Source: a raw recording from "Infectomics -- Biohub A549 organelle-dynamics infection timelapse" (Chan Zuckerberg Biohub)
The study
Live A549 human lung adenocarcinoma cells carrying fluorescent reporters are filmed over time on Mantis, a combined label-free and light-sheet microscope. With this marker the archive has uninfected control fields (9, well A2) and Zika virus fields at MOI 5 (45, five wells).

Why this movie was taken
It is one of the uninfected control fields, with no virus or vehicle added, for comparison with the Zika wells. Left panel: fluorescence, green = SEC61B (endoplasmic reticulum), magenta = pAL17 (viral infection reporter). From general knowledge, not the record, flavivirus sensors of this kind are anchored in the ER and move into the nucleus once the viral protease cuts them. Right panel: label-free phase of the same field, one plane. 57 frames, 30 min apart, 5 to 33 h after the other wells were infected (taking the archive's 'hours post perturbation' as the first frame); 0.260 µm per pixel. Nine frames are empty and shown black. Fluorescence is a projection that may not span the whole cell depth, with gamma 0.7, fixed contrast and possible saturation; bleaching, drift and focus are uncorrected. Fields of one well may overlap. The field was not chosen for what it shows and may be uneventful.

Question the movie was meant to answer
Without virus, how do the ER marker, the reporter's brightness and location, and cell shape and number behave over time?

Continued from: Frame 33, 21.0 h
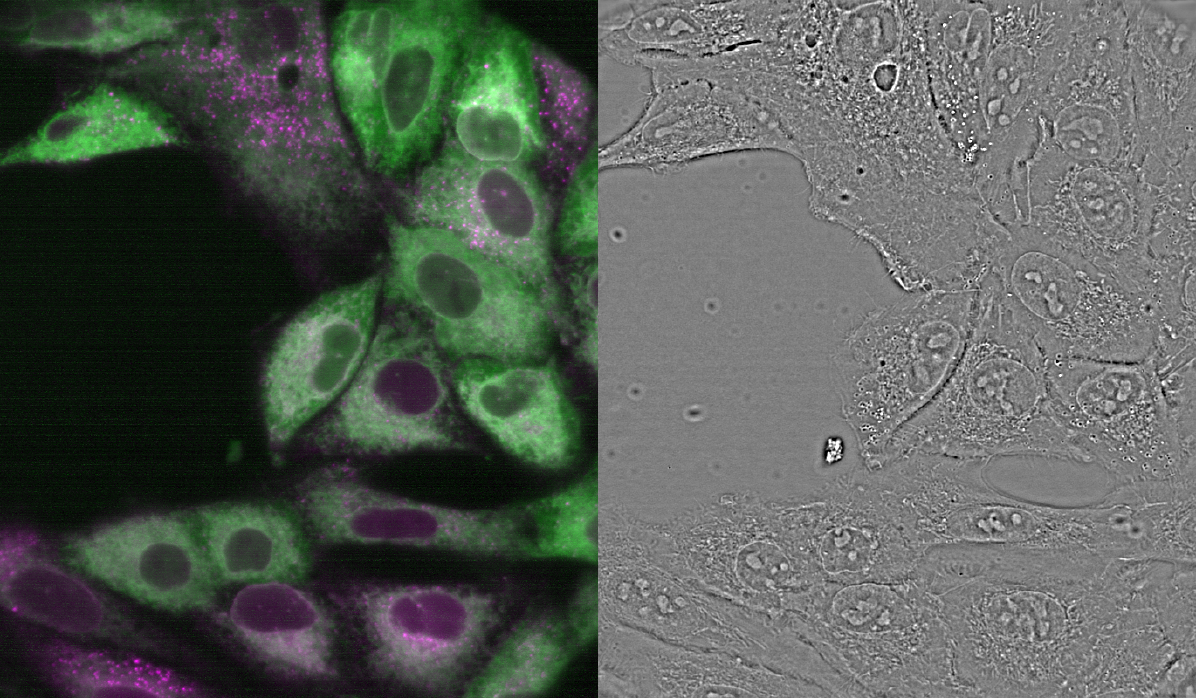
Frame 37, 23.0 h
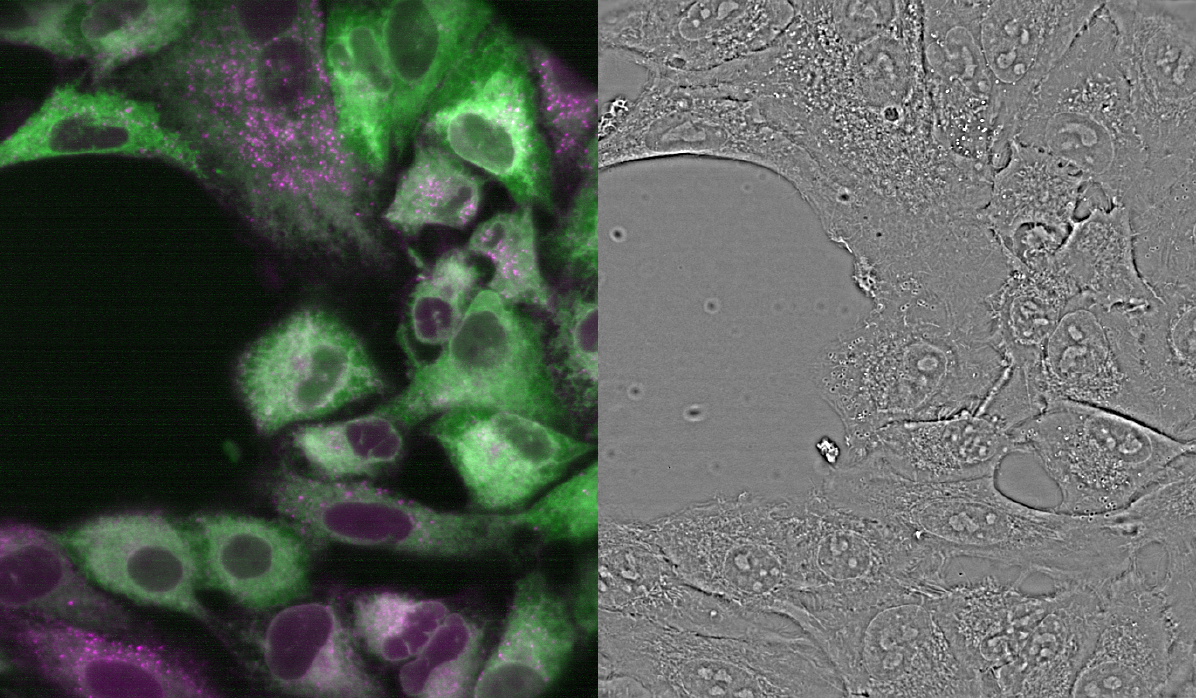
Three reporter-bearing cells divide almost together, supporting a healthy, cycling culture. The triangular cell has lost its nuclear outline by 22.0 h while still wedged, elongated, between neighbours. By 22.5 h its daughters are well apart, and the SEC61B-rich column cell then spreads between them. The lower reporter-rich cell rounds onto retraction fibres with a clear chromosome plate at 22.0 h, and its daughters hold reporter-filled nuclei by 22.5 h. The upper punctate cell follows: its nucleus opens by 22.5 h, and two daughters are separate by 23.0 h, both inheriting puncta.

The triangular and lower daughters' nuclei are lobed and creased by SEC61B-marked membrane, so some lobing probably arises as the ER wraps uneven chromatin, not only from cytoskeletal load. The upper daughters' nuclei remain reporter-poor, probably because import has barely begun or little of their reporter is soluble.

The vacuole shrinks steadily, consistent with a transient macropinosome or endosome. Non-dividing cells show no general nuclear reporter rise.

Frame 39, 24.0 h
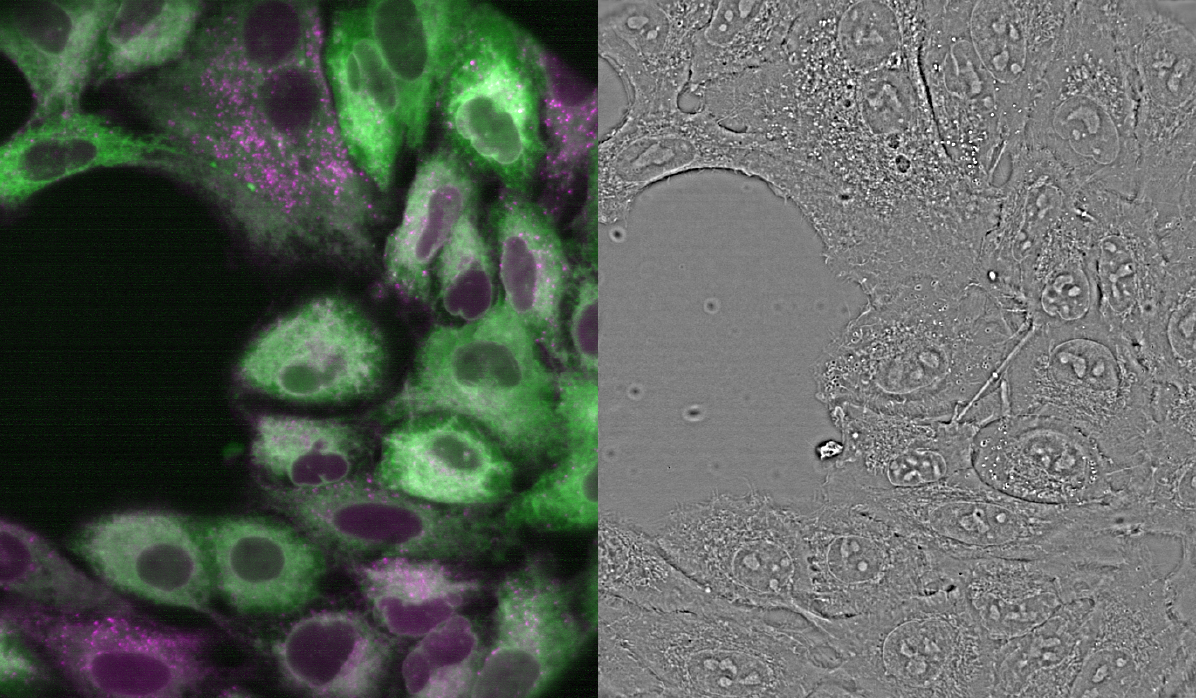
The upper punctate daughters reload their nuclei with reporter within about half an hour, so my doubt at 23.0 h is settled: import had barely begun, and at least some of their reporter is soluble. Diffuse signal fills both nuclei by 23.5 h and persists as they lengthen at 24.0 h, while puncta remain in the cytoplasm, probably because they are vesicle-bound or aggregated.

The triangular cell's daughters resolve much of their nuclear creasing as they recover. The SEC61B-lined folds seen at 23.0 h shrink to a notch in the upper nucleus, whereas the lower one stays bilobed with a small adjoining reporter-filled lobe, possibly a micronucleus. Expanding chromatin and nuclear import probably stretch the new envelope smooth.

The right-hand vesicle-rich cell moves into the gap beside the lower daughter, closing it by 23.5 h, then withdraws its pointed end and rounds. The SEC61B-rich column cell's nucleus becomes notched again. Established nuclei show no general reporter rise.

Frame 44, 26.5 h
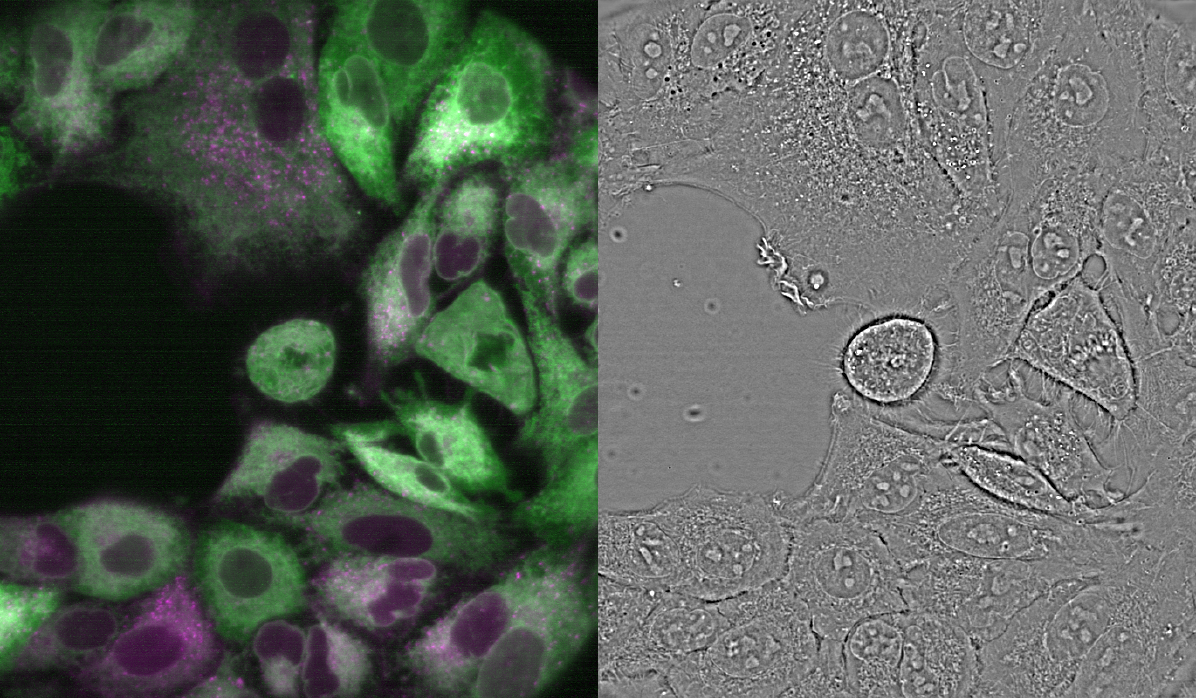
A wave of divisions passes through this uninfected group, with three mitoses completed or under way at the centre, two below and probably another at the right edge, where a cell is round at 26.0 h and has a reporter-filled nucleus at 26.5 h. The rounding of the right-hand vesicle-rich cell at 24.0 h was mitotic entry: it is a ball by 24.5 h, two blebbed daughters by 25.0 h, and both flatten with ER-ringed nuclei by 26.5 h. Those nuclei stay reporter-poor, whereas the lower reporter-rich cell, with a dark chromosome patch at 25.0 h, gives daughters with reporter-filled nuclei by 26.0 h. A cell at the left edge divides similarly. These daughters resemble their parents, but the match need not last: the elongated cell that divided at 12.5 h began reporter-rich, and its daughters are now comparatively dim.

By 26.5 h the left vesicle-rich cell has rounded onto retraction fibres, and the SEC61B-rich column cell has lost its nuclear outline around an angular chromosome mass while staying polygonal, probably held by neighbours.

The possible micronucleus of the triangular cell's lower daughter was probably a nuclear lobe: it merges into one smooth outline by 25.0 h, then indents again. Non-dividing nuclei show no general reporter rise.

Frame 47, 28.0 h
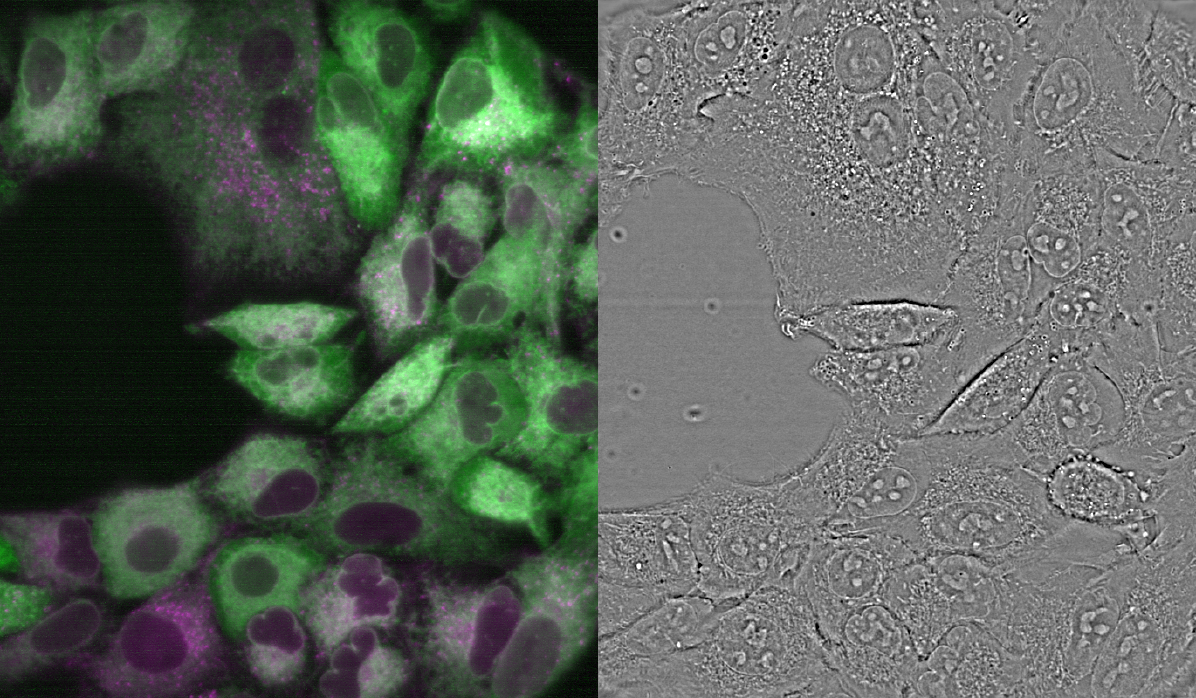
Both cells caught in mitosis at 26.5 h finish dividing within half an hour, and a third follows. By 27.0 h the left vesicle-rich cell has become two daughters with ER-ringed nuclei, which then flatten side by side. The SEC61B-rich column cell also splits despite never fully rounding, and blebs line its daughters briefly, probably through cortical contraction at mitotic exit. Its sister, born with it at 6.0 h and since moved to the top of the column, holds a dark metaphase band at 27.0 h, is dividing at 27.5 h and has a daughter nucleus by 28.0 h. The sisters have thus cycled almost together, in about 21 h, though now several cell lengths apart. All these nuclei stay reporter-poor, again like their parents.

The column daughters' nuclei are smooth ovals by 27.5 h, but by 28.0 h the upper has a SEC61B-lined fold and the lower deep indentations. Expansion alone therefore does not keep an envelope smooth; excess membrane or changing cytoskeletal load could fold it as the cells re-spread.

The right-hand vesicle-rich daughters part: one becomes a spindle with several small ER-ringed compartments, possibly nuclear lobes or vacuoles, while the other contracts. A second mitosis so soon is unlikely. Established nuclei show no general reporter rise.

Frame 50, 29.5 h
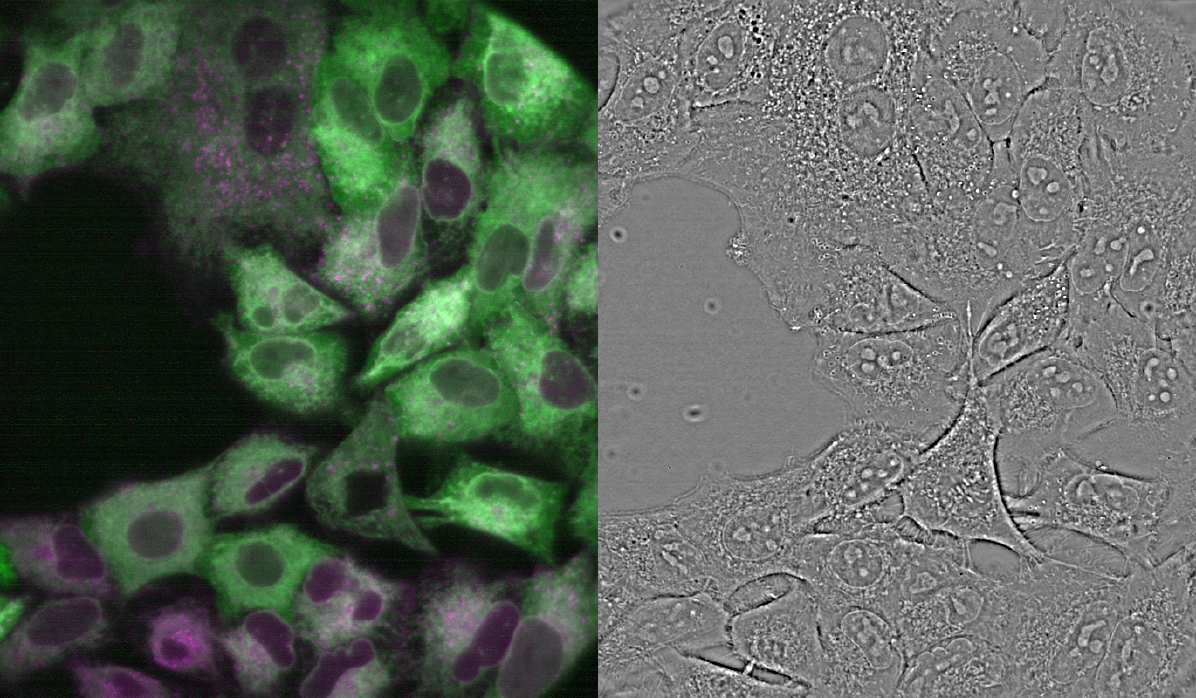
Two more reporter-rich cells enter mitosis, so the uninfected population is still cycling late in the movie. The punctate cell at the lower left is a ball on retraction fibres around a dark chromosome patch at 29.0 h. By 29.5 h it has become two apparent daughters, at least one with reporter back in a small nucleus. The broad cell in the lower group keeps its reporter-filled nucleus until 29.0 h. By 29.5 h it has drawn into an angular shape, with an ER- and reporter-free block, probably condensed chromosomes, replacing that nucleus.

The cells from the earlier wave smooth their envelopes: the column daughters' fold and indentations largely resolve by 28.5 to 29.0 h, so these too were transient. The spindle-shaped vesicle-rich daughter's compartments give way to one elongated nucleus, favouring lobes, though vacuoles could have shrunk; one left-hand daughter remains multilobed. The contracted sister re-spreads around an ER-ringed nucleus, ruling out a second mitosis. Established nuclei show no general reporter rise.

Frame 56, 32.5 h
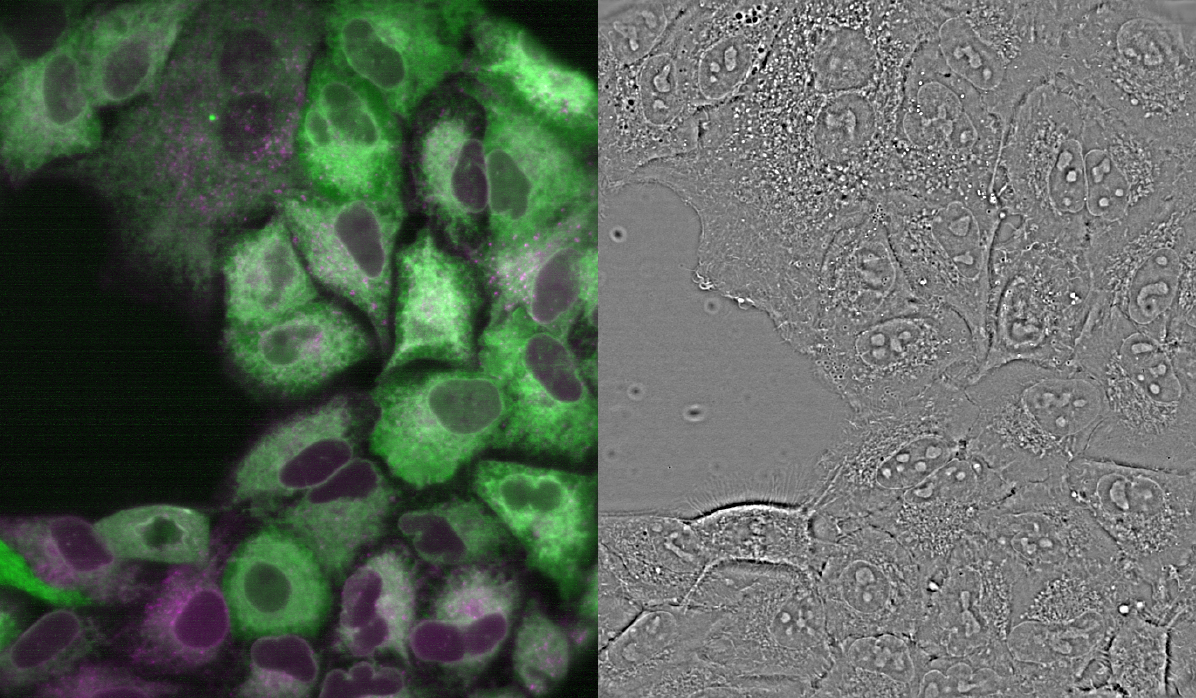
The broad lower cell completes mitosis and reloads its reporter quickly, again without virus. By 30.0 h two daughters replace it, each with a small ER-ringed nucleus already containing reporter. Both nuclei have enlarged and filled by 30.5 to 31.0 h. The upper one then lies flat against a neighbour's nucleus, and the lower one becomes lobed, so folding persists as these cells re-spread. The punctate lower-left cell likewise regains a large reporter-filled nucleus.

At 32.5 h the moderate SEC61B cell beside the open space enters mitosis, half an hour after it still had an oval nucleus. It has narrowed onto retraction fibres around an irregular chromosome patch. It is one of the two lower daughters born at 13.0 h, so its cycle took about 19.5 h. A cell at the lower right has contracted onto retraction fibres at 32.0 h, with a row of bright granules in phase that is probably its chromosome plate, so it too is probably dividing.

The vesicle-rich former spindle broadens and its nuclear outline fades in SEC61B, but its nucleus and nucleoli remain visible in phase. ER probably overlies the nucleus in a thicker cell, so this is not mitosis. Established nuclei still show no general reporter rise.

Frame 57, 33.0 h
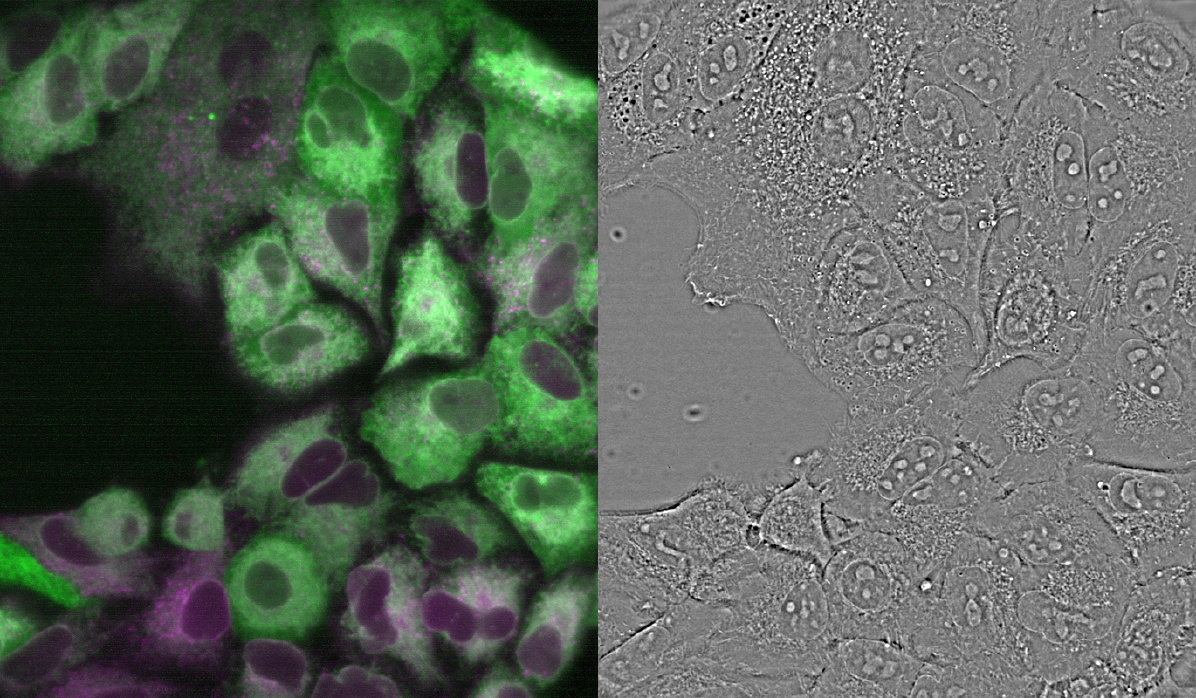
The moderate SEC61B cell completes mitosis within half an hour, so this uninfected population is still cycling at the end of the movie. Two daughters, already well apart, replace the cell that held the irregular chromosome patch. Each has a small nucleus, on the side facing its sister. Phase shows the right daughter still contracted and the left lying against its neighbour, so re-spreading lags behind division. The lower-right cell that contracted at 32.0 h re-expands around a clear, reporter-bearing nucleus, as expected after division, though I cannot identify its sister with confidence.

The vesicle-rich former spindle narrows, and its nucleus and nucleoli persist in phase beneath the ER, again arguing against mitosis. Nuclear folding continues both ways: one lower reporter-rich nucleus pinches into two lobes while its multilobed neighbour becomes more continuous.

Established nuclei show no general reporter rise; those followed early lost about half their signal by 18.5 h, and reporter-rich nuclei have stayed low since. The virus-free baseline is thus an intact ER, cell-to-cell reporter differences on a falling overall level, and nuclear signal that empties and refills with division.

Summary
Uninfected A549 cells grew from scattered, spread cells into a crowded layer, dividing and crawling throughout. SEC61B-marked ER filled the cytoplasm and ringed interphase nuclei. At mitosis the nuclear rim disappeared, the ER stayed outside the chromosomes, and new rims formed, usually within an hour of the first visible sign of mitosis. Divisions ran through the whole movie (5.0-6.5 h, 10.5-13.0 h, 14.5-17.5 h, 29.0-33.0 h), with a cluster at 22.0-28.0 h. Five cells followed by eye from birth to their next mitosis took about 16.5 to 21 h.

pAL17 occupied cytoplasm, puncta and, to very different degrees, nuclei. Reporter-rich nuclei lost their signal when the envelope opened (12.5 h) and regained it as nuclei re-formed (13.0 h), so part of the reporter is probably soluble and importable without virus. Between divisions nuclear reporter faded, roughly halving by 11.5 to 18.5 h in the nuclei followed. Nuclei folded and lobed as cells migrated, contacted neighbours or re-spread after division; some smoothed within hours, others stayed lobed. No infection-like nuclear accumulation spread through the field.

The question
The movie answers this well for one field. The ER stays continuous and ring-forming from 5.0 to 33.0 h. Its brightness varies between cells and also in time: mean SEC61B in covered areas falls by almost half by 17 h and partly recovers, with the brightest cells saturated at first. Nuclear reporter is present at 5.0 h, differs between cells and falls; reporter-rich nuclei are dimmer from 19.5 h on than at 5.0 h. Cytoplasm fades too, so bleaching, turnover and dilution cannot be separated. The same measurement in two other control fields of this well also found every nucleus tracked over 5.0-19.5 h falling (14 of 14 across the three fields, which may overlap), whereas in two Zika fields most rose (11 of 16). A related ER-anchored, protease-released reporter likewise showed no nuclear increase in uninfected cells and a rise from about 8 h after dengue infection [PMC9640912]. Cells flatten, elongate and round to divide; visible number rises from about 16 to nearly 40, through division and entry from outside. A within-cell nuclear rise outside mitotic exit, not nuclear signal itself, is therefore the evidence for infection.

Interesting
1. Nuclear reporter is only loosely inherited. Reporter-rich and reporter-poor parents gave similar daughters at 25.0-28.0 h, but the elongated cell had the brightest nucleus measured at 5.0 h, and its daughters dropped by about 40% within 3 h of birth. Expression, background cleavage, dilution or bleaching could contribute. Moderately sure. Test with lineage tracking, nuclear-to-cytoplasmic ratios, a bleaching control, an uncleavable reporter, and blots for cleaved product.

2. Nuclear lobing can reverse within 0.5-2 h (11.5-12.5 h; 28.0-29.0 h), yet the lower reporter-rich daughters born at 22.5 h remain among lobed nuclei to the end, and the top vesicle-rich cell's nucleus stays cleft for hours after 17.5 h. Cytoskeletal load, excess envelope or uneven chromatin could cause it. Sure of the shape changes, unsure of cause; rotation may mimic some. Test with 3D lamin imaging, traction measurements, and brief actomyosin or microtubule inhibition.

3. Several cells entered mitosis while angular or wedged among neighbours and still divided (22.0, 26.5, 27.0 and 29.5 h), whereas the left vesicle-rich cell became a ball (26.5 h). Crowding or adhesion may restrain rounding. Sure of these events, unsure of cause. Test on confining micropatterns with a chromosome marker, scoring rounding, mitotic duration and segregation errors.

4. The column cell and its sister, born at 6.0 h, entered mitosis within about half an hour of each other near 27 h although they had moved apart; the two reporter-rich sisters born at 5.5 h divided about 3 h apart (22.0 and 25.0 h). Inherited cell-cycle state could synchronise some sisters. Two pairs followed by eye cannot settle it. Test by tracking many sister pairs with a cell-cycle reporter.

